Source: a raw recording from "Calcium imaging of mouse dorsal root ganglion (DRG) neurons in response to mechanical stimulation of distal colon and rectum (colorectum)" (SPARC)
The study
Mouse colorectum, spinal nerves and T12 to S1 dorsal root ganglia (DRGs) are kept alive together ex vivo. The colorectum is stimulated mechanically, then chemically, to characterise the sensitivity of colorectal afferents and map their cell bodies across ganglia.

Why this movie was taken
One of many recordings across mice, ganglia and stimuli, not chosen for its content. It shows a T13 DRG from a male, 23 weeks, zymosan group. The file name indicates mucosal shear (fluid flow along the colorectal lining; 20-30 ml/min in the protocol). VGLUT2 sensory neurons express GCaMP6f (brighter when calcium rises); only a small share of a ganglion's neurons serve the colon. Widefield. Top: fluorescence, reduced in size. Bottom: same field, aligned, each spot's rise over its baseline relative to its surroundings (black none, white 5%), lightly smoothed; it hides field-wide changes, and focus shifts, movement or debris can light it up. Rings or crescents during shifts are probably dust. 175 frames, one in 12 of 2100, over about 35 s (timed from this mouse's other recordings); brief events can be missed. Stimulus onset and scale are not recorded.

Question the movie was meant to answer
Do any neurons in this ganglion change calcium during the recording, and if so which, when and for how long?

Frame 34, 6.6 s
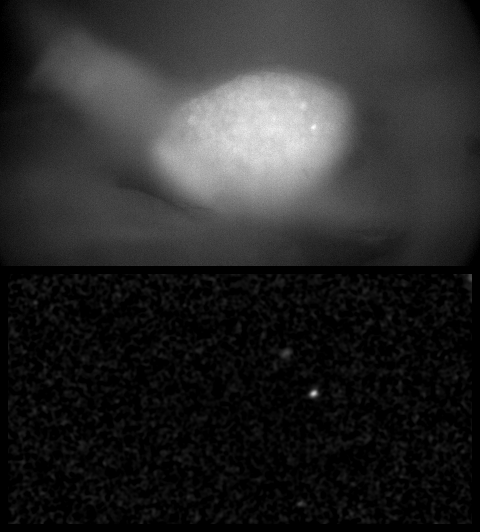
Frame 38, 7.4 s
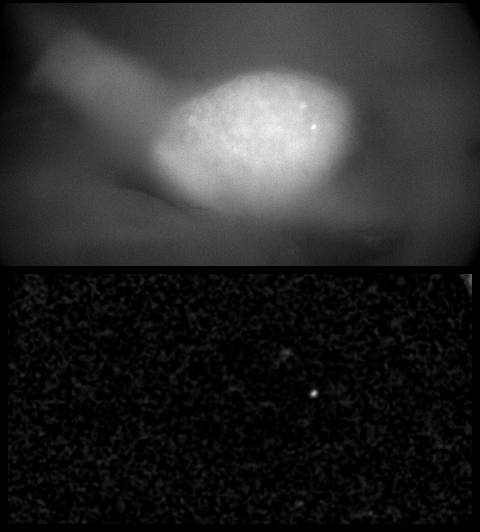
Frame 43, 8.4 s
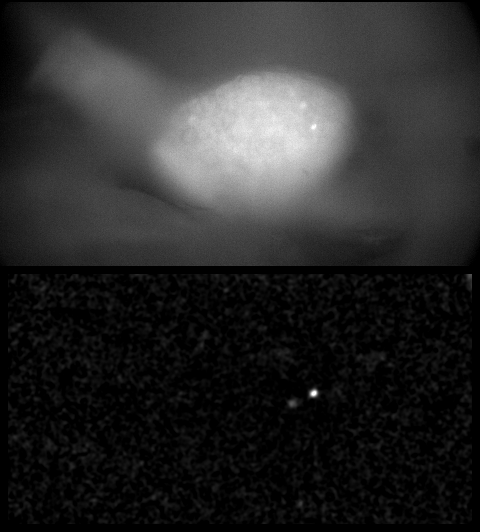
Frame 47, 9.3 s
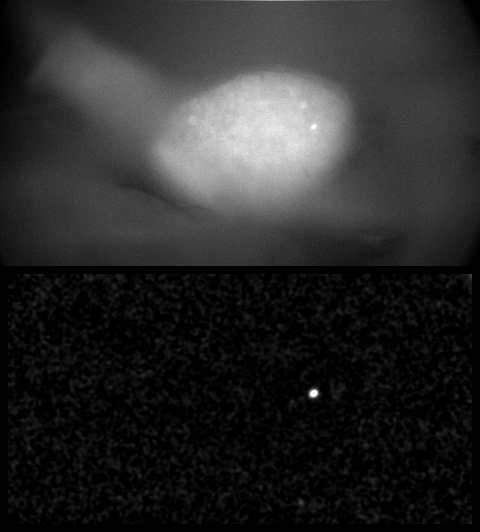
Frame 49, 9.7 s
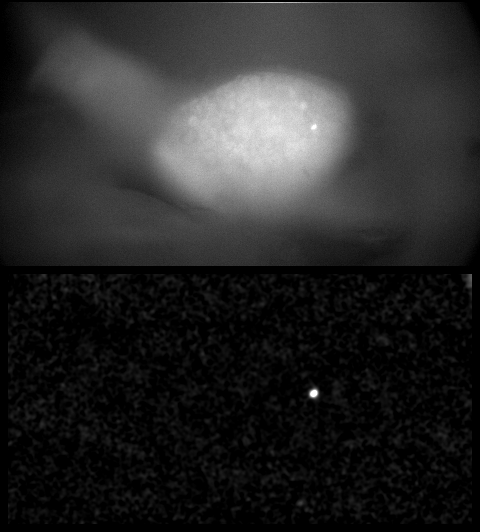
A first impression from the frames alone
Long, slowly adapting calcium load that begins within a second of the tissue shaking and ends near its stop. Seen: the soma starts loading at 5.6-5.8 s, after shaking begins near 4.8-5.0 s. It reaches the 5% display ceiling at 8.4 s, stays there to about 18.5 s, and is in noise by 27 s, close to the end of shaking at about 26.5 s. Its equally bright neighbour stays flat. Established (cited in the notes): mucosal afferents answer shear but usually give brief bursts. Inference: if shaking marks flow, this is an unusually sustained shear response, perhaps sensitised in the zymosan group. Because the same cell is flat in a distension recording at this focal level, it is a candidate mucosal afferent. The cell was also raised before shaking, so spontaneous firing that overlaps flow by chance remains possible.

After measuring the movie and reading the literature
Gut sensory cell active during flow, and before
One sensory neuron in a ganglion that serves the mouse gut was active in three waves over about 20 seconds while fluid probably flowed through the colon, but it was already active before the flow and was seen in focus in only one flow trial, so a flow response cannot be told apart from the cell's own bursting.

What is missing comes first. This is one cell in one flow trial. No other movie shows it in focus under flow, no valve time is logged, colonic origin is unproven, and no saline shear recording is offered. The population test of flow locking is null: 3 of 27 active cells in four shear movies rise within 2 s of shaking onset, against about 1.8 expected, and 2 of 27 pass a circular-shift test.

What is seen is solid. A small soma near the free end of this T13 ganglion brightens by 13-15% over noise of about 0.5%, while its bright neighbour stays below 2%. The same course is in the unprocessed, unaligned pixels, with a steady surround, so neither alignment, display nor movement made it.

The first reader's timing is broadly right and the shape is not. The plateau is the 5% display ceiling. Uncapped, the cell rises at 6.0 s and 8.4 s, sags, falls to about 3% at 21.5 s, rebounds at 22.5 s and declines from about 24.5 s, 2-3 s before movement ends. It was also active before: raised at the first frame, with a new rise 2 s before shaking. 'Slowly adapting load' should be replaced by 'repeated bursting'.

Shaking probably marks flow: all four shear movies share a window starting at 4.6-6.0 s, and the source runs its valves from the acquisition program. This is inference.

Whether flow drives the cell cannot be told. For it: the main rise comes 1.2 s after shaking starts, the trace fits the window better than 96-98% of its own circular shifts, and it is silent in a distension movie at nearly the same focus, where an in-plane cell is active. Against it: the pre-flow activity, the collapse during flow, the early decline, and post hoc choice of the brightest cell. Ongoing activity is common here: 10 of 27 cells are raised just before shaking, and at least 5 of 11 cells in distension movies rise before any movement. One cell I had counted as an onset repeat in the other mouse rises before shaking and is withdrawn. I put flow drive at about 0.5 and chance overlap at about 0.4.

Shear-only responders are already classed as mucosal in the source, and GCaMP6f summation above 0.5 Hz makes long loads ordinary. A review calls mucosal afferents silent at rest with brief bursts; this cell differs, but sustained drive, sensitisation and spontaneous firing all remain possible. Only an example time course is new. Repeated full-rate flow trials on this cell would be the decisive test.

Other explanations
1. Spontaneous or ongoing bursting overlapping flow by chance, about 0.4. For: A's own pre-flow activity; 10 of 27 active cells in the 4 shear movies are raised by more than 4 noise SD just before shaking, for example Lyr2 (305,93) 7.7% and 20200529 (230,180) 15.1%, which then decays during flow; in the two distension movies 5 of 11 cells have a detected rise at 2.6-4.6 s, before movement at 5.4-5.8 s (313,103; 293,136; 268,125; 303,160; 292,136), and a sixth (334,100) at 4.6 s is borderline. Long loads also occur without shear (268,125 in distension, 16.8 s above half). Against: A is quiet throughout the 35 s distension movie and after about 28 s here.
2. Flow-linked but not mucosal shear (tissue pull, pressure), about 0.08, counted separately from the best reading. For: the ganglion shakes; no colonic label. Against: distension also moves it and A stays flat.
3. Motion, focus, dust or processing artefact, below 0.02: same course in unprocessed pixels, flat neighbour and ring.
4. Zymosan-sensitised mucosal afferent: untested; no saline shear movie is offered.

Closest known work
Nearest: PMC7991386 (opened): same lab, preparation and method, shear-only cells classed as mucosal, evoked spikes usually below 2 Hz. Differs: younger mice, no zymosan, no within-stimulus time course in the text read.
PMC6513768 (opened): 791 lumbosacral colorectal afferents, 29% mucosal in L6; Fig 3C caption announces a typical shear response; GCaMP6f summates above 0.5 Hz. Differs: lumbosacral, no zymosan.
PMC6288476 (opened, review): mucosal afferents generally silent at rest, brief bursts to stroking. A differs on both, though maintained flow is not a brief stroke.
PMC11017743 (opened, excerpts): spontaneous calcium transients in L4 DRG neurons in inflammation models. Supports the spontaneous rival; differs in tissue and indicator.
Left as new: only one example time course, three waves over about 20 s in one T13 cell with prior activity.

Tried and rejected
Motion, focus or processing origin: rejected. Shear Lyr2 as a failed repeat of A: rejected, since B is lost there too. 20200529 cell (297,189) as a flow-onset repeat: withdrawn, it rises 1.2 s before that movie's shaking. Population proof of flow locking: null. My earlier shift result p 0.017 weakens to 0.040 when settling movement is included in the window. Lyr2's automatic window end (34.4 s) is stretched by late jitter and its shift p values there depend on it: 268,124 is 0.034 with the fixed window, 0.063 with the long one. Illumination onset as cause of raised first frames: not tested; it would not explain A's rise at 2.8 s. Focus match between Lyr1 shear and distension is close but not exact (landmark contrast 1.116 versus 1.087). Searches found no direct report of a prolonged shear response or a zymosan effect on mucosal afferents.

